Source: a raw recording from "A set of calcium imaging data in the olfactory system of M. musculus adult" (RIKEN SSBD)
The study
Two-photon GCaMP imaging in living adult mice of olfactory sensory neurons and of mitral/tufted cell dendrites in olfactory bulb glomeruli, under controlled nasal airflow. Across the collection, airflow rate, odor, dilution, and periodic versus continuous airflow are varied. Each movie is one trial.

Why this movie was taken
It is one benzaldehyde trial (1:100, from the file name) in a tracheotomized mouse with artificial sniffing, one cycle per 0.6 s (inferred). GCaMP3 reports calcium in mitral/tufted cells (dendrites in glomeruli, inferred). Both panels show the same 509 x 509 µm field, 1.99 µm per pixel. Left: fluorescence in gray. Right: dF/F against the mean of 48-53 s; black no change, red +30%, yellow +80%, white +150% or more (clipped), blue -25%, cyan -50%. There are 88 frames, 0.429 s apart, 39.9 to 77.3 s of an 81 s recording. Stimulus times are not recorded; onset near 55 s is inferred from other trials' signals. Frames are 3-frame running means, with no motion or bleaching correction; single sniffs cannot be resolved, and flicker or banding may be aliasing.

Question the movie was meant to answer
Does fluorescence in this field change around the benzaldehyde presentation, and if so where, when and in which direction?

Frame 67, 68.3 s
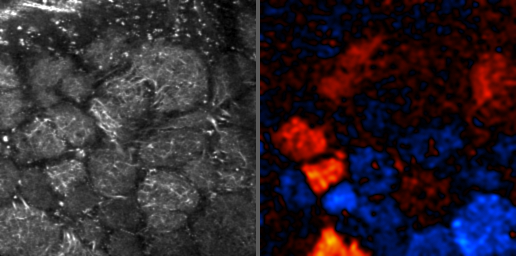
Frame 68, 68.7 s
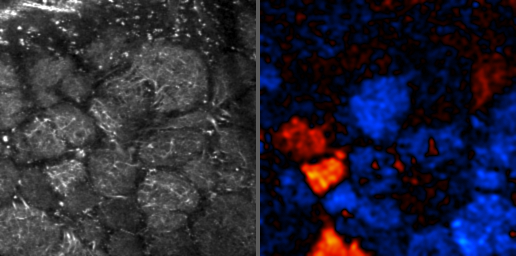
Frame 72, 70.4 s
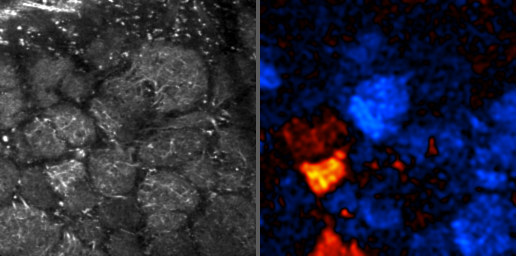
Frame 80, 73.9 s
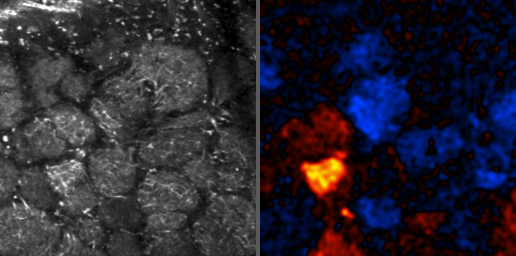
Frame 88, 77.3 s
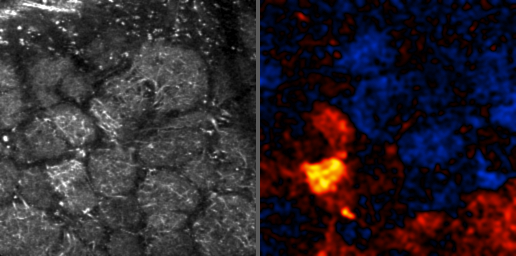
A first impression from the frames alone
Deep post-offset calcium loss is strongest in the brightest process bundle of a weakly driven glomerulus. Seen: this unit was only about +12-15% during odor, then drops in one frame to about -18% and deepens to about -24%, lasting many seconds. In the close-ups the low is not uniform: parallel streaks along the flank are deepest. They lie over the bright bundle in the gray panel, which looks dimmer after 70 s than before odor. Inference: some of that bundle's resting brightness may be tonic calcium in active dendrites, so the undershoot would expose ongoing (perhaps sniff-driven) activity being switched off. A drop this size below the pre-odor mean requires appreciable calcium-dependent baseline signal. An undershoot proportional to prior excitation does not explain it.

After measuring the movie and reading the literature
Odor's end silences a rhythmically active glomerulus
When the odor response ended, one smell-processing unit that had flickered at the rate expected from the artificial sniffs fell well below its resting brightness for about nine seconds and its flicker weakened, as if ongoing activity had been switched off; its bright fibers seemed to dim most only because they hold proportionally the least background light.

After the benzaldehyde response ends, the upper-central glomerulus does go dark. Odor brightened it by only about 10%; within about a second it then fell to about 20% below its pre-odor level, stayed low for several seconds and was recovering by the last frame. The large neighbor and static landmarks barely changed and fine structure stayed in register, so drift, bleaching and focus are poor explanations. The running mean can blur the step but not create a nine-second low.

The bright bundle is deepest in the raw map, about -27% against -15% in the dimmest tissue. That contrast comes from dividing by unsubtracted background, which makes up more of a dim pixel. A pixel-by-pixel comparison that needs no background estimate gives the same slope in the bundle band (0.63) and the rest (0.62), and bright processes elsewhere fall as far. This meets the first reader's own refutation test for a special bundle.

Their broader idea, that resting brightness includes ongoing activity, does better. A 0.6 s sniff sampled every 0.43 s should appear as a 0.66 Hz beat; the pre-odor field shows it, and the target has the largest of 21 outlined glomeruli. Across those 21, beat strength goes with later suppression (rho -0.63; -0.57 without the target), whereas the odor-onset response, brightness and power at other frequencies do not. In 7 of 7 suppressed glomeruli the beat sinks below its own lowest pre-odor value while they are dark.

Several results go the other way. Five strongly beating glomeruli are not suppressed, and one weakly beating one is. By counts, 6 of 11 against 1 of 10, the association is marginal (p 0.063). The beat also weakens after odor in half of the ten little-changed glomeruli, so some general change in sniff drive may contribute, although airflow cannot have stopped: two lower glomeruli keep a full beat.

Seen: a uniform loss of signal, and a weaker beat. Inferred: that the beat is sniff-driven calcium and that its suppression dims the glomerulus (0.7). Untested: whether weaker receptor input or inhibition in the bulb is responsible, and whether the drive is mechanical airflow.

Known ingredients cover most of this. Activating inhibitory glomeruli reduces respiration-driven mitral/tufted firing (PMC5179112), and suppression shows only where ongoing activity is high (PMC6597857). What is left is the relation across glomeruli in calcium around odor offset, possibly a floor effect, from one trial. The source paper was unavailable and may plot this trial. Deciding tests: repeat trials, stopping airflow without odor, and receptor-axon imaging at offset.

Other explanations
1. Bundle-specific loss of tonic dendritic calcium (first reader's emphasis), under 10%. For: deepest in raw dF/F. Against: equal slopes, and equal falls in bright processes elsewhere.
2. Focus or position shift, about 3%. For: up to 0.25 px lateral shift. Against: glomerulus-bounded, stable landmarks and neighbor, preserved fine structure. Axial position was not measured independently.
3. Altered or weaker sniffing after odor as sole cause, about 10%. For: the beat also weakens after odor in several unsuppressed glomeruli. Against: the lower-right and lower-mid glomeruli have full or larger beats after odor (0.024 and 0.025), so airflow had not stopped. Could contribute.
4. Loss of receptor input (OSN adaptation or masked peripheral inhibition) versus inhibition within the bulb: not separable here, about 45:55. These are sub-causes of the best explanation.
5. Undershoot in proportion to excitation, about 4%. Against: odor plateau against post-odor level, rho -0.02 over 21 glomeruli; the oval rises 66% and falls 11%, the target rises 13% and falls 33% (ellipses). One strongly excited glomerulus (yellowlow, +94%) does fall 22%.
6. Hemodynamic darkening, about 3%. Against: fast onset, glomerular boundaries, opposite signs in neighbors.

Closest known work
Nearest: PMC5179112 (passages opened), single mitral/tufted units in mice. Same: neurons with spontaneous respiration-driven firing, which optical activation of other, inhibitory glomeruli reduces (9 of 11 inhibitory regions in its Fig. 6D passage). Differs: electrical recording, light instead of odor, no seconds-long post-odor low or glomerular calcium.
PMC6597857 (passages opened): two-photon GCaMP6f with artificial inhalation. Same: clean-air inhalation-linked activity; suppression seen only when ongoing activity is high enough. Differs: per-inhalation, in cells, 0.25 Hz.
PMC3610170 (passages opened): sniff-locked mitral/tufted fluorescence, with higher resting fluorescence in awake animals in line with more spontaneous activity. Differs: no link to undershoot in the passages read.
PMC4585128 (passages opened): habituation through reduced peripheral input. Differs: later responses, not baseline loss.
PMC3578271 (abstract only): offset coding in juxtaglomerular cells.
Post-odor 'afterimage' work (Patterson et al. 2013) is recalled, not found.
Left as new: only the across-glomerulus relation, in one trial, between the pre-odor beat and later undershoot in glomerular calcium.

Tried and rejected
A first automatic mask merged the target with neighbors; its region values were dropped for a hand outline. Frame 1 as the same pattern as post-odor: correlation 0.32, but 0.31 also at frame 16. Motion as the beat: shift amplitude 0.003 px. Control frequencies in tiles: 0.3 and 0.5 Hz give rho 0.02, but 0.72-0.78 Hz give -0.54 to -0.62 at four- to five-fold lower amplitude, read as leakage and not proven. In the 21 ellipses, mean power at eight frequencies away from 0.66 Hz gives rho -0.01. A claim that beat loss is confined to suppressed glomeruli was dropped: it also weakens in several unsuppressed ones.

